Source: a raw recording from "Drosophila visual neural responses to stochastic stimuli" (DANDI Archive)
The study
The authors image neurons of the motion-detection circuit in the optic lobe of living Drosophila by two-photon microscopy while the flies view visual stimuli. They alter ion channel expression in single cell types to ask how the timing of excitatory and inhibitory inputs relates to the speed tuning of motion detection.

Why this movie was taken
It is one of many recordings in the collection, from a female control fly with no manipulation listed; other flies overexpress the potassium channel slowpoke in Mi1. One panel shows axons of Mi1 neurons, excitatory medulla inputs to the direction-selective T4 cells, with GCaMP6f (brighter when calcium rises; 930 nm excitation). The clip is an excerpt, raw frames 9613-10392 of 11369, with 4 averaged per frame: about 0.31 s per frame, 0 to 59.69 s, taking the stated 13 Hz (a series header says 3 Hz, taken to be an error). Scale and what was shown during the clip are not stored. Frames appear already motion-corrected, so black margins and jumps can occur; 3 raw frames were moved back. Smoothing is 1 px, contrast fixed, bleaching uncorrected. Horizontal stripes or uniform flicker are probably stray stimulus light. Orientation may be rotated or mirrored.

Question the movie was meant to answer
How does calcium in control Mi1 axons vary over time during a session with visual stimuli, and where?

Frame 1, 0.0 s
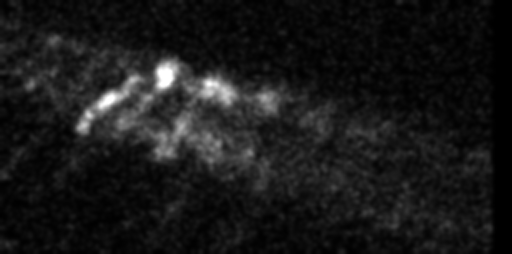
Mi1 neurons repeat once per column across the fly's medulla, so each samples roughly one point in visual space. In other work, photoreceptors signal to the lamina neuron L1, and activating L1 lowers Mi1 calcium in layers M8–M10 (PMC6079023). Brightening hyperpolarizes L1 and lifts that inhibition, so Mi1 depolarizes, calcium enters its axon, and acetylcholine release excites T4 dendrites in layer M10. Glutamate from L1 is not the whole story: ON responses in the medulla rest on both glutamate- and GABA-gated chloride channels (PMC6845231), so "L1 inhibition" in these notes stands for the main candidate, not a proven cause. Slowpoke, a calcium-activated potassium channel, should alter Mi1's response timing when overexpressed; this control fly shows calcium with no such manipulation listed.

Here GCaMP6f picks out an arched row of axonal swellings, probably the terminals of neighbouring columns, with a second, fainter tier of processes beneath, partly joined to the row by thin neurites. The tiers could be two levels of the Mi1 arbors or one layer cut obliquely; the frame cannot decide. One compact swelling, an elongated neurite beside it and the next terminal along the row are brightest, while terminals farther along fade. That unevenness may mean higher calcium in those columns, but indicator expression and focal depth would also produce it. Only changes over time within each terminal can separate activity from this baseline.

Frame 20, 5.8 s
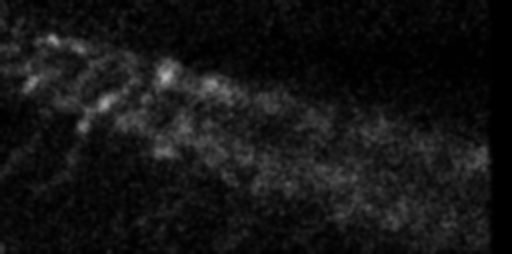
Calcium in the central Mi1 columns probably surges almost at once and then swings twice more while declining. The compact terminal, elongated neurite, next terminal and lower tier climb to a peak at 0.3 s, and the compact terminal and elongated neurite lose roughly half of it by 0.9 s. Both recover by 1.5–1.8 s, dim by 2.5–3.1 s, rise again by 3.7–4.0 s and fall to under half of that by 5.8 s. GCaMP6f can follow changes over a second, so inhibition repeatedly lifting and returning could explain this, but the stimulus timing is unknown.

Other columns join only later. Terminals beyond the elongated neurite and the far end stay low through the first swings, climb with the rise near 4 s, reach their height at 4.0–4.6 s and then decline, ending at or slightly above their starting level. This argues against a uniform change in excitation or bleaching, and fits columns viewing different points in space. A tilt of the tissue through the focal plane could contribute, since fine neurites sharpen and blur meanwhile.

Parallel neurites now visible between the tiers favour two arbor levels joined by columnar axons. The faintness at the far end was not a fixed baseline.

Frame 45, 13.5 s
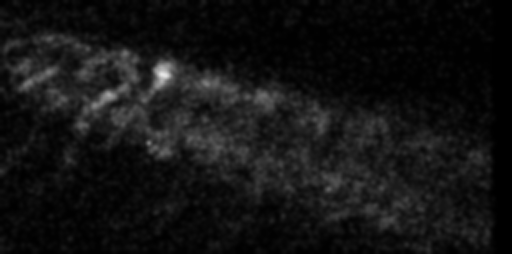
Calcium now probably rises and falls together across many Mi1 columns. The whole row brightens to about 6.5 s, including the columns beyond the elongated neurite and the far end, then loses about two thirds of its signal by 8.3 s and stays low for a full second, to 9.2 s. The trough keeps the same faint outline of terminals and neurites, so a sideways shift alone cannot explain it. Brightness changes over much of the visual field could do this by making inhibition of Mi1 strengthen or lift in many columns together, but the stimulus is unknown, and brief defocus remains possible: a process below the lower tier is clear from 9.8 to 10.5 s and then weakens.

The recovery is staggered. A lower-tier patch flares at 10.2 s, when the next terminal also peaks; the compact terminal and elongated neurite peak at 11.1 s. All fall by 11.7–12.0 s and rebound at 13.2 s. Column differences therefore persist on top of the shared swings: at 13.5 s the compact terminal is almost as bright as at 11.1 s, the elongated neurite less so. A neurite running from that terminal toward the lower tier supports columnar axons joining two levels.

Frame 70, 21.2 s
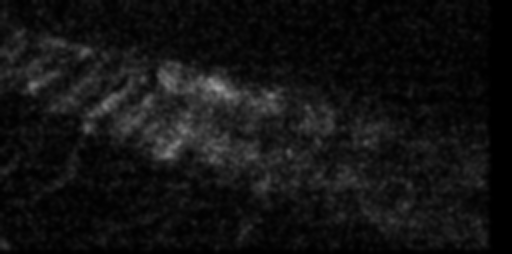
Mi1 columns share two brief surges here and then part company. Calcium probably rises along the whole row at 15.1 s, with a swelling in the upper row beyond the elongated neurite among the brightest, drops by 15.7 s and rises again at 16.9 s, when the compact terminal and elongated neurite double and the far end brightens too. By 17.8 s all have lost half or more of that signal. Brief lifting of inhibition over many columns could do this.

The next recovery is staggered. The next terminal and a lower-tier patch lead at 18.8–19.4 s; the compact terminal and elongated neurite then peak at 20.3 s, and the next terminal, with the patch, overtakes them at 20.6 s. All fall by 21.2 s, the compact terminal most, which leaves the next terminal brightest. Different input to each column could produce this order, but the compact terminal also loses its dense core and broadens, so a focal shift probably contributes. The columns beyond the elongated neurite and the far end stay fairly low throughout this recovery.

A thin process continues from the elongated neurite beyond the lower tier at 16.0, 20.0 and 21.2 s. If this is the Mi1 axon arriving from more distal medulla, the upper row is probably the terminal end, near M9–M10. Its recurrence shows a lasting structure moving in and out of view.

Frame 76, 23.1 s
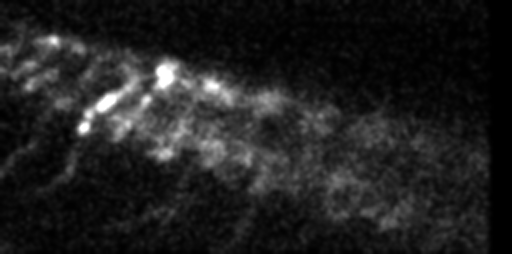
Calcium probably surges in the Mi1 columns, most strongly in the compact terminal and elongated neurite. Both are dimmest near 21.5 s, recover slightly, then climb steeply after 22.5 s to their brightest by 23.1 s. Release from L1 inhibition would explain this, letting Mi1 depolarize and calcium enter, though the stimulus is still unknown.

Focus contributes, since the compact terminal regains its dense core by 22.5 s, but it is unlikely to be the whole cause: the thin process below the elongated neurite is visible at both 21.2 and 23.1 s, while the neurite itself is far brighter at the end.

The lower tier and the far end also brighten by 23.1 s, so a shared rise underlies the local one. The next terminal gains less and loses its lead, so columns still differ in size of response. The elongated neurite now resolves into beads, probably varicosities. A second thin process beside the first fits several Mi1 axons entering from the same side.

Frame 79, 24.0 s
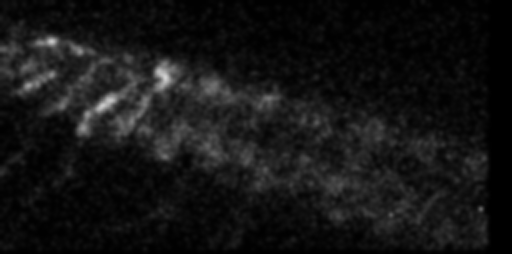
The surge in the Mi1 columns probably ends here. The compact terminal and elongated neurite stay near their peak through 23.4 s, though saturated contrast hides its exact timing. They dim slightly by 23.7 s and drop steeply by 24.0 s, along with the next terminal and much of the lower tier. Renewed L1 inhibition could close Mi1's calcium channels while pumps and buffers clear the calcium; GCaMP6f's decay is fast enough to show much of such a fall within a few tenths of a second.

A focal shift probably exaggerates the last step: the thin processes below the tiers, clear at 23.4 s, nearly vanish, while parallel neurites beyond the elongated one sharpen. Terminals on that side keep much of their brightness, which could mean sustained calcium in those columns or better focus.

At 23.4 s a neurite runs unbroken from the compact terminal toward the lower tier, strengthening the case for columnar axons joining two arbor levels.

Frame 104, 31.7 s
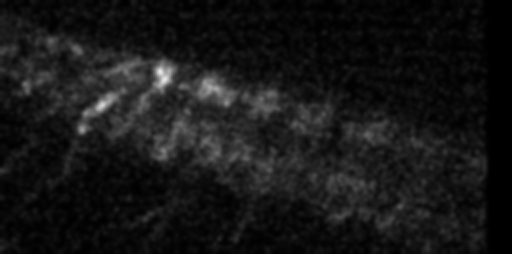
Calcium in the Mi1 columns probably passes through two troughs separated by short row-wide surges, then recovers selectively. Nearly all columns continue to fall to 24.3 s, then rebound at 25.2 s, when the columns beyond the elongated neurite and the lower tier roughly double while the compact terminal gains much less. All fade by 26.2 s. Within one 0.3 s step at 26.8 s the compact terminal, elongated neurite, next terminal and lower tier double again, the far end rises with them, and a lower-tier patch flares. By 27.4–27.7 s they are back near the earlier trough. The parallel neurites at 27.7 s are arranged much as at 25.2 s but far dimmer, so lost calcium explains this trough better than defocus alone. Inhibition that lifts and returns over many columns could cause such brief pulses, though the stimulus is unknown.

From 28.3 s the compact and next terminals and the elongated neurite rebound, with further peaks at 30.2 and 31.1 s. The columns beyond and the far end stay mostly weak, perhaps because their points in visual space remain dark, apart from a short rise in the columns beyond at 29.8–30.2 s; blurred neurites there at 31.7 s suggest focus also contributes.

The rise reaches farther along the upper row by 31.7 s, resolving separate, fairly regular swellings that fit one terminal per column. More thin processes beneath the lower tier support several Mi1 axons entering from that side.

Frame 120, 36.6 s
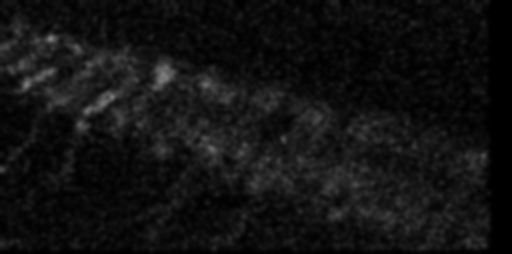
Calcium probably surges through the Mi1 columns again, stays high for over a second and then drains in two stages. The compact terminal and elongated neurite dim by 32.6–32.9 s, while the next terminal briefly leads, then jump at 33.2 s as the lower tier and the axons beneath it brighten. The elongated neurite and its end bead go on rising to 33.8 s. Release from L1 inhibition could do this, with calcium rising along the axon shafts as well as in the terminals, although better focus may also reveal the shafts.

The columns beyond the elongated neurite strengthen from 33.5 s, so their earlier weakness was temporary. The compact terminal and elongated neurite stay high through 34.5 s, drop by about a third at 34.8 s, hold there to 35.4 s and fall again by 36.0 s. GCaMP6f can follow a faster fall, so the intermediate shelf probably reflects excitation being only partly withdrawn before it is lost.

At 36.6 s the elongated neurite has the same width as at 33.2 s but well under half the brightness, which favours lost calcium over defocus there. The columns beyond it retain crisp neurites while the lower tier and far end are faint, so columns still differ, with focus probably contributing.

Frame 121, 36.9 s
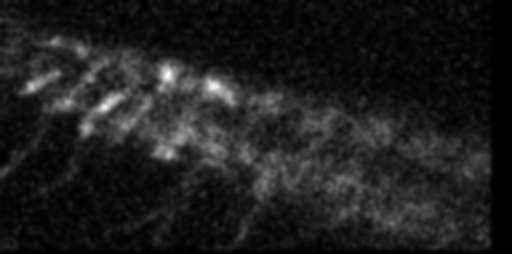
Calcium probably surges again across the Mi1 columns, within a single 0.3 s step that ends the low period since about 36.0 s. The compact terminal and elongated neurite roughly double, the lower tier nearly triples, and the far end also doubles from its faint baseline, so in proportion this is a row-wide event. The tissue-free background stays dark, which argues against stray stimulus light. Release from L1 inhibition over much of the visual field could open Mi1's calcium channels this quickly, though the stimulus is unknown.

The next terminal and a lower-tier patch gain most, about three- and four-fold, and the next terminal now rivals the compact one; the columns beyond the elongated neurite gain least. These columns may be driven differently this time, so response size varies from one surge to the next.

Focus probably exaggerates the step: the tissue also shifts slightly, the compact terminal regains its dense core, and axons beneath the lower tier sharpen, including one below the middle of the row. The elongated neurite, already sharply outlined at 36.6 s and no wider now, is the better evidence for a true calcium rise.

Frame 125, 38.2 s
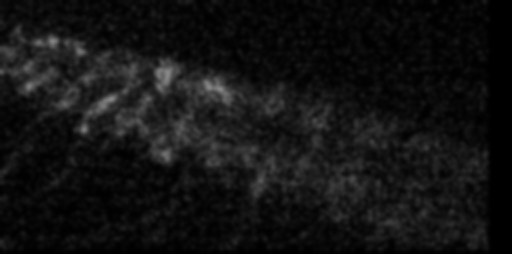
Calcium probably stays high in the Mi1 columns for most of a second and then falls almost everywhere at once. The compact and next terminals, the elongated neurite and the lower-tier patch remain bright through 37.8 s, then all lose nearly half their signal by 38.2 s, as do the far end and the columns beyond. This abrupt end resembles the surge that ended at 24.0 s; the one that began at 33.2 s was also held, but its fall paused halfway. Sustained release from L1 inhibition, followed by its return over many columns, could produce it, though the stimulus is unknown.

At 38.2 s the elongated neurite and the compact terminal keep much the same outlines as at 37.8 s, so lost calcium explains the drop better than defocus alone. Focus still drifts: the compact terminal changes from a dense core to a hooked shape during the plateau.

Timing is not identical everywhere. A small swelling in the upper row beyond the elongated neurite becomes brightest only at 37.5–37.8 s, while the far end is already a little below its 36.9 s level, perhaps from local input or focus.

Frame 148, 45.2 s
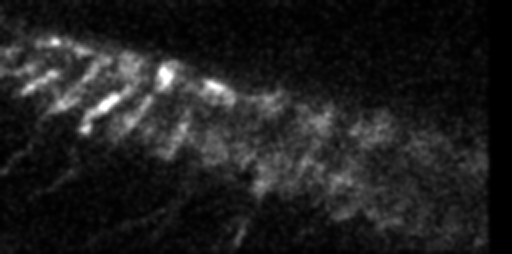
Calcium in the Mi1 columns probably bottoms out, surges twice in a few columns, and then rises along the whole row. After a trough at 38.8 s, the compact terminal, elongated neurite and next terminal climb to a peak at 40.0 s, dip by 40.6 s and reach a higher peak at 41.5 s, joined by a neurite beside the elongated one. Through both, the columns beyond and the far end stay close to their lows. L1 inhibition may have lifted over only a small patch of visual space. All are dim again at 42.8 s, though the elongated neurite breaks into patches, so defocus contributes there.

The next rise is wider: the columns beyond and the far end join from 43.1 s. After a first crest at 43.4–44.0 s and a dip near 44.6 s, the whole row surges at 45.2 s, when the columns beyond reach their highest level so far, as if inhibition was released over more of the visual field. Several structures match earlier peaks, so bleaching has not dominated.

At 45.2 s, regularly spaced parallel neurites cross between the tiers, and the elongated neurite looks like one of them. It is probably a columnar axon segment with varicosities rather than a separate kind of terminal.

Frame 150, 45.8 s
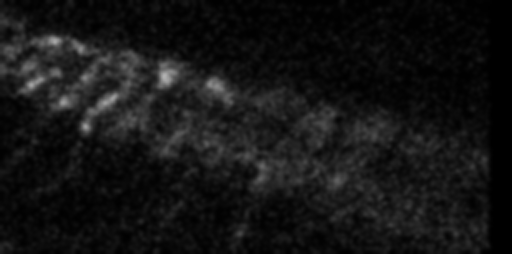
Calcium in the Mi1 columns probably drops as soon as the row-wide surge has built up, with no plateau after 45.2 s like the one from 36.9 to 37.8 s. The compact and next terminals, the elongated neurite, the columns beyond it and the far end all dim together, the compact terminal and elongated neurite losing about a quarter to a third of what remains in each 0.3 s step. Returning L1 inhibition over many columns could stop calcium entry. A roughly constant fractional loss fits pumps and buffers clearing the remaining calcium while GCaMP6f releases it, although two steps are few and the brightest structures were saturated at 45.2 s.

The elongated neurite and the bead at its end keep their outlines while dimming, which favours lost calcium. Defocus probably adds to the fall elsewhere: the compact terminal loses its dense core, and the parallel neurites beneath it and the next terminal break up by 45.5 s. The columns beyond the elongated neurite lose least and remain relatively visible, so the decline is shared but uneven.

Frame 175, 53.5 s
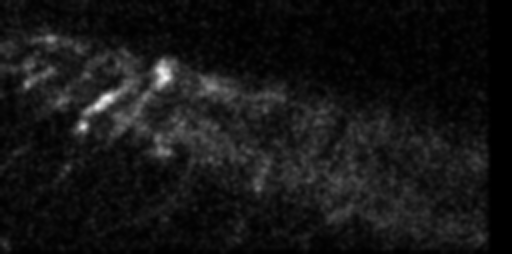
Calcium in the Mi1 columns probably keeps pulsing rather than staying low. After a dip at 46.2–46.5 s the row brightens at 46.8 s and again at 47.7–48.0 s, when the next terminal and lower-tier patch peak and the far end is as bright as in the 45.2 s surge. The signal collapses at 48.3 s, the compact terminal more than the next one, and the true low lasts from 48.6 to 49.5 s. An upper-row swelling beyond the elongated neurite flares alone at 49.8 s. The compact terminal and elongated neurite then climb three- to four-fold to 50.5 s, while the columns beyond hardly change, and subside by 51.7 s. At 52.6 s they double within one 0.3 s step, stay high to about 53.2 s and are declining by 53.5 s. L1 inhibition may lift over many columns in the first pulses and more locally in the later ones, but the stimulus is unknown.

At 51.1 s the elongated neurite and a parallel one beside it are clearly outlined yet modest in brightness, so defocus alone cannot explain the fall. The strong recoveries argue against bleaching as its main cause.

Through the last two pulses the columns beyond gain much less, unlike the row-wide surge at 45.2 s. The parallel neurite now links the compact terminal to the lower tier, again fitting a columnar axon.

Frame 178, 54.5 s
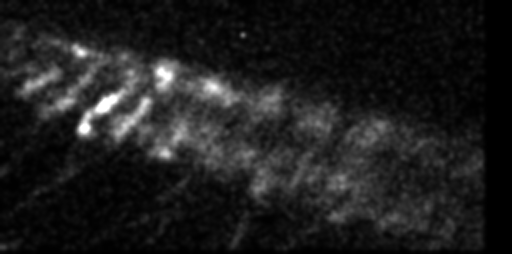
Calcium in the Mi1 columns, partway down from the surge of the preceding second, probably turns and climbs again over about a second rather than in one step as at 36.9 s. The rise starts together: by 53.8 s the end bead has gained more than half, and the columns beyond, the far end, the next terminal and the elongated neurite all brighten modestly. It continues through 54.2 and 54.5 s, when the end bead, the parallel neurite and the next terminal have about doubled. The compact terminal, already high, gains least. Renewed lifting of L1 inhibition over many columns could produce this, much like the build-up to 45.2 s, though the stimulus is unknown.

The far end gains about half of its own faint signal, as much in proportion as the elongated neurite, and its upper row now resolves into separate, regularly spaced swellings, again fitting one terminal per column. Focus probably contributes: the parallel neurite breaks up at 53.8 s and then sharpens, and an axon beneath the lower tier comes into view. The elongated neurite, sharply outlined throughout, is better evidence for a true calcium rise.

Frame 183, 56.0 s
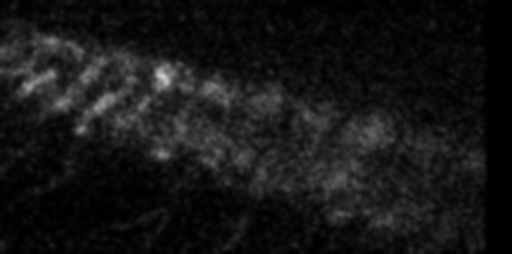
Calcium in the Mi1 columns probably dips, surges a second time and then drains, with the second surge weighted toward different columns. Nearly all columns dim by 54.8 s, although the elongated neurite and its end bead keep their outlines, so lost calcium probably contributes. They rebound by 55.1 s and peak around 55.4 s. The columns beyond the elongated neurite double and reach their highest level yet, and the far end also exceeds its 54.5 s level, whereas the next terminal and the parallel neurite do not fully recover. L1 inhibition may have returned briefly and then lifted most over a shifted patch of visual space, though the stimulus is unknown and a focal shift could favour one side.

The fall is spread over two steps, the compact terminal losing roughly a quarter of its signal by 55.7 s and a fifth of the rest by 56.0 s, which leaves it brightest. The far end and next terminal hold on through 55.7 s and then drop. Blurring of the neurites probably exaggerates the last step.

At 55.1 s a varicosity beyond the elongated neurite tapers into a thin axon below the lower tier, strengthening the case that Mi1 axons enter from that side.

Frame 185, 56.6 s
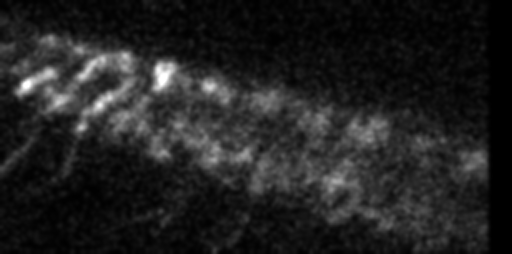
Calcium in the Mi1 columns probably finishes draining by 56.3 s and then surges within one 0.3 s step, the third rise in little over two seconds. At 56.3 s the compact terminal is dimmer still, while the elongated neurite, its end bead and the axon leaving it are sharply outlined, so low calcium explains this trough better than defocus. By 56.6 s the compact terminal, elongated neurite and lower tier have about doubled, and the columns beyond, the next terminal and the far end have gained 70 to 80 per cent. The far end reaches its highest level yet, so this surge takes in the whole row. Renewed release from L1 inhibition over many columns could open Mi1's calcium channels this fast, though the stimulus is unknown.

The axon below the end bead does not brighten with the neurite above it. Calcium may enter mainly at the varicosities, but the shaft could also be slipping out of focus. At 56.3 s it runs without a break from the end bead, the clearest evidence yet that the elongated neurite is a segment of a columnar axon.

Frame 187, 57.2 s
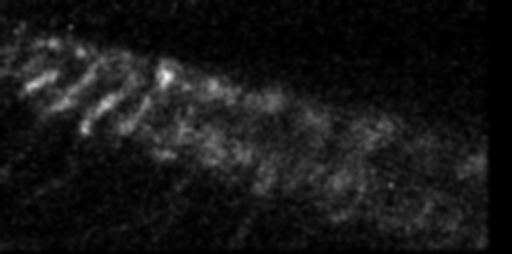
Calcium in the Mi1 columns probably stays high for one more 0.3 s step and then falls across the row, making this surge brief. At 56.9 s the columns beyond the elongated neurite and the compact terminal remain bright, and the end bead strengthens slightly, while the far end already begins to fade. By 57.2 s all of them are dimmer, including the next terminal and lower tier. L1 inhibition returning over many columns could stop calcium entry, though the stimulus is unknown.

Defocus is a poor explanation beside the compact terminal: the neurites there keep their outlines or become more continuous as they dim. Four of them now lie parallel and fairly evenly spaced, and one links the compact terminal to the lower tier, which fits one axon segment per column.

The axon below the end bead is still faintly visible at 56.9 s and lost by 57.2 s, so its dimness cannot establish that calcium enters mainly at varicosities; focus may also have moved.

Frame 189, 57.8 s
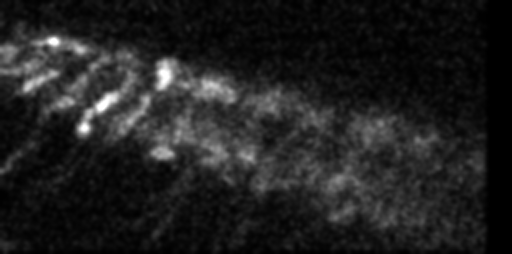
Calcium in the Mi1 columns probably drains further by 57.5 s and then surges within one 0.3 s step. The compact terminal, elongated neurite and an upper-row swelling beyond it rise about two and a half- to three-fold, the end bead slightly more, and the next terminal, lower tier and columns beyond about double. The far end gains least, a little over half. Release from L1 inhibition over many columns, strongest for some, could do this.

Focus contributes at both steps: the compact terminal loses its dense core and regains it, and the set of axon shafts visible below the tiers changes. The shaft below the end bead shows no matching rise, so the surge is not a simple change in overall brightness.

With peaks near 54.5, 55.4, 56.6–56.9 and now 57.8 s, the surges recur about once a second. Repeated brightening in the stimulus could pace them, but so could rhythmic brain movement through the focal plane, and four peaks may be chance.

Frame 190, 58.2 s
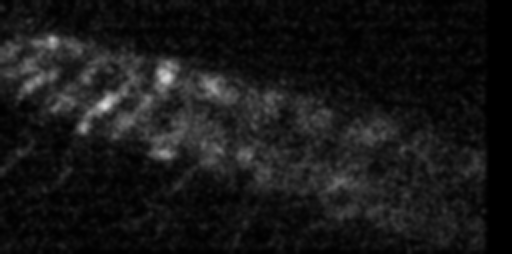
Calcium in the Mi1 columns probably begins to fall within one 0.3 s step of the 57.8 s peak, so this surge, unlike the one before it, shows no plateau. The compact terminal, elongated neurite, next terminal, lower tier, columns beyond and far end all drop to about 60 to 70 per cent of their peak, and the end bead to half. So even a fall suggests that excitation is withdrawn from the whole row together. L1 inhibition returning over these columns could stop calcium entry while pumps and buffers clear what remains, though the stimulus is unknown. The fall is incomplete: the same structures still stand out, and saturation of the brightest at 57.8 s hides part of their drop.

The elongated neurite stays joined to its end bead and the lower-tier patch keeps its place, which favours lost calcium there. Focus probably contributes elsewhere: the compact terminal's elongated core becomes rounder, the neurite between it and the elongated one grows diffuse, and different stretches of axon shaft appear below the tiers.

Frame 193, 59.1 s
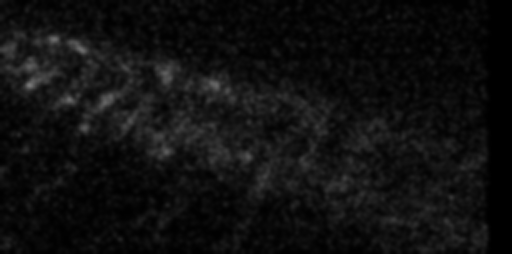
Calcium in the Mi1 columns probably drains to a low level over the second after the 57.8 s surge. The compact terminal, elongated neurite and next terminal lose most by 58.5 s, then the fall slows through 58.8 and 59.1 s. That shape fits calcium entry stopping as L1 inhibition returns, with pumps and buffers clearing the rest while GCaMP6f unbinds it, though the stimulus is unknown.

Lost calcium explains the trough better than defocus around the compact terminal: a neurite running from it toward the lower tier sharpens at 58.5 s just as the terminal dims, and at 59.1 s a thin parallel neurite is crisp but faint. Focus still drifts, since the lower-tier patch fades, returns and fades again. The columns beyond the elongated neurite dim least, so the decline is again uneven.

No new surge has started 1.3 s after the last peak. This weakens the suggested once-a-second rhythm, without excluding a looser one, because earlier intervals were nearly as long.

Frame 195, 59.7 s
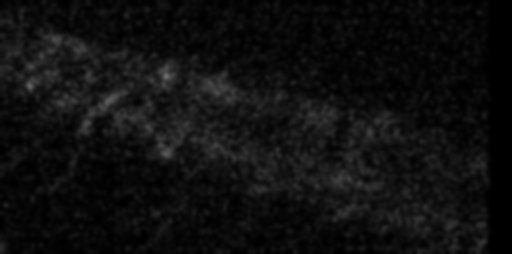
Calcium in the Mi1 columns probably stays low as the clip ends, with the columns beyond the elongated neurite now fading too. They had dimmed least by 59.1 s. One neurite there is still crisp at 59.4 s, but by 59.7 s the varicosities and upper-row swellings are faint. Excitation may have been withdrawn later in these columns, though the focal plane also moves. The compact terminal dips slightly at 59.4 s, to about its lowest of the clip, when the next terminal briefly leads.

The elongated neurite fades, then re-forms by 59.7 s as one strand through its end bead to an axon below the lower tier. This repeats the 56.3 s view and again fits a columnar axon. Because the shaft shows while calcium is apparently low, its appearance during the 33.2 s surge is weak evidence for calcium rising there.

With no surge 1.9 s after the last peak, a steady once-a-second rhythm now looks unlikely. A slower one fits better: the row was also low near 9, 39 and 49 s, about ten seconds apart where they are consecutive. Without the stimulus record, shared visual drive and brain movement cannot be fully separated.

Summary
Mi1 neurons relay brightness changes to T4. In other work, brightening hyperpolarizes L1, lifting its inhibition of Mi1, with GABA receptors also contributing to ON responses (PMC6845231); calcium then enters Mi1's axon and drives acetylcholine release. Here GCaMP6f shows calcium probably pulsing in a row of Mi1 columns, on a changing local pattern. Surges peaked near 0.3, 4, 6.5, 11.1, 15.1, 16.9, 20.3, 23.1–23.4, 26.8, 30.2, 33.2–34.5, 36.9–37.8, 40.0, 41.5, 45.2, 47.7–48.0, 50.5, 52.6–53.2, 54.5, 55.4, 56.6–56.9 and 57.8 s. The longest row-wide lows were near 8.3–9.2, 38.5–39.4, 48.6–49.5 and 59.1–59.7 s. Some rises took one 0.3 s step (36.9 s), others about a second (54.5 s); some surges were held, others collapsed at once. Changing inhibition of Mi1 could explain these patterns, but the stimulus is unknown and focal drift contributes. Signal at the end of the clip's surges matches the start, so bleaching is not dominant. Parallel neurites joining the tiers, and axons entering beneath, fit columnar axons ending in the upper row, probably near M9–M10.

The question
Partly answered. Calcium in these control axons probably varies in shared surges lasting from under a second to about two seconds, over a slower rise and fall of about 10 s. That slow cycle is modest here, about a sixth of the variance of the tissue signal, but about two fifths in the columns beyond the elongated neurite and at the far end. A component near 10 s also appears in four Mi1 recordings from other flies, one control and three with slowpoke overexpressed, so a repeating stimulus is a better guess than brain movement for it. In absolute terms changes are strongest in the compact terminal and elongated neurite and weakest toward the far end; in proportion the far end often changes nearly as much. Compare 56.6 s, when the whole row is bright, with 59.7 s, when it is faint, and 41.5 s, when only the central columns rise. The best evidence against pure defocus is the elongated neurite, as narrow when dim at 36.6 and 56.3 s as when bright. Without stimulus timing, no single surge can be called a visual response, and uneven expression or focus may affect the spatial pattern.

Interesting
1. Columns take turns. At 40.0–41.5 s the central columns surge while those beyond stay near their lows; at 55.4 s those beyond are at their highest. Over the 10 s cycle the central columns peak about 2 s before those on either side, and leaving out any one cycle does not remove this. Each column may follow its own point in visual space. Moderately sure of the order, unsure of the cause. Test: map receptive fields, repeat identical stimuli and co-image a calcium-insensitive fluorophore.

2. Surges end differently: all columns at once at 38.2 s, but in two stages with a shelf after the 33.2–34.5 s surge. Returning inhibition may be complete or partial, or calcium clearance may vary. Low confidence, given focus and saturation. Test: image faster with voltage and glutamate indicators during controlled flashes, with GABAergic C2 feedback, which reduces Mi1's response (PMC13211874), silenced.

3. The elongated neurite runs through its end bead into an axon at 56.3 and 59.7 s, with varicosities along it. It is probably one columnar axon segment, and calcium might enter mainly at varicosities. Fairly sure of the anatomy; the calcium idea is a guess. Test: sparsely label single Mi1 cells, image volumes and locate calcium channels and active zones.

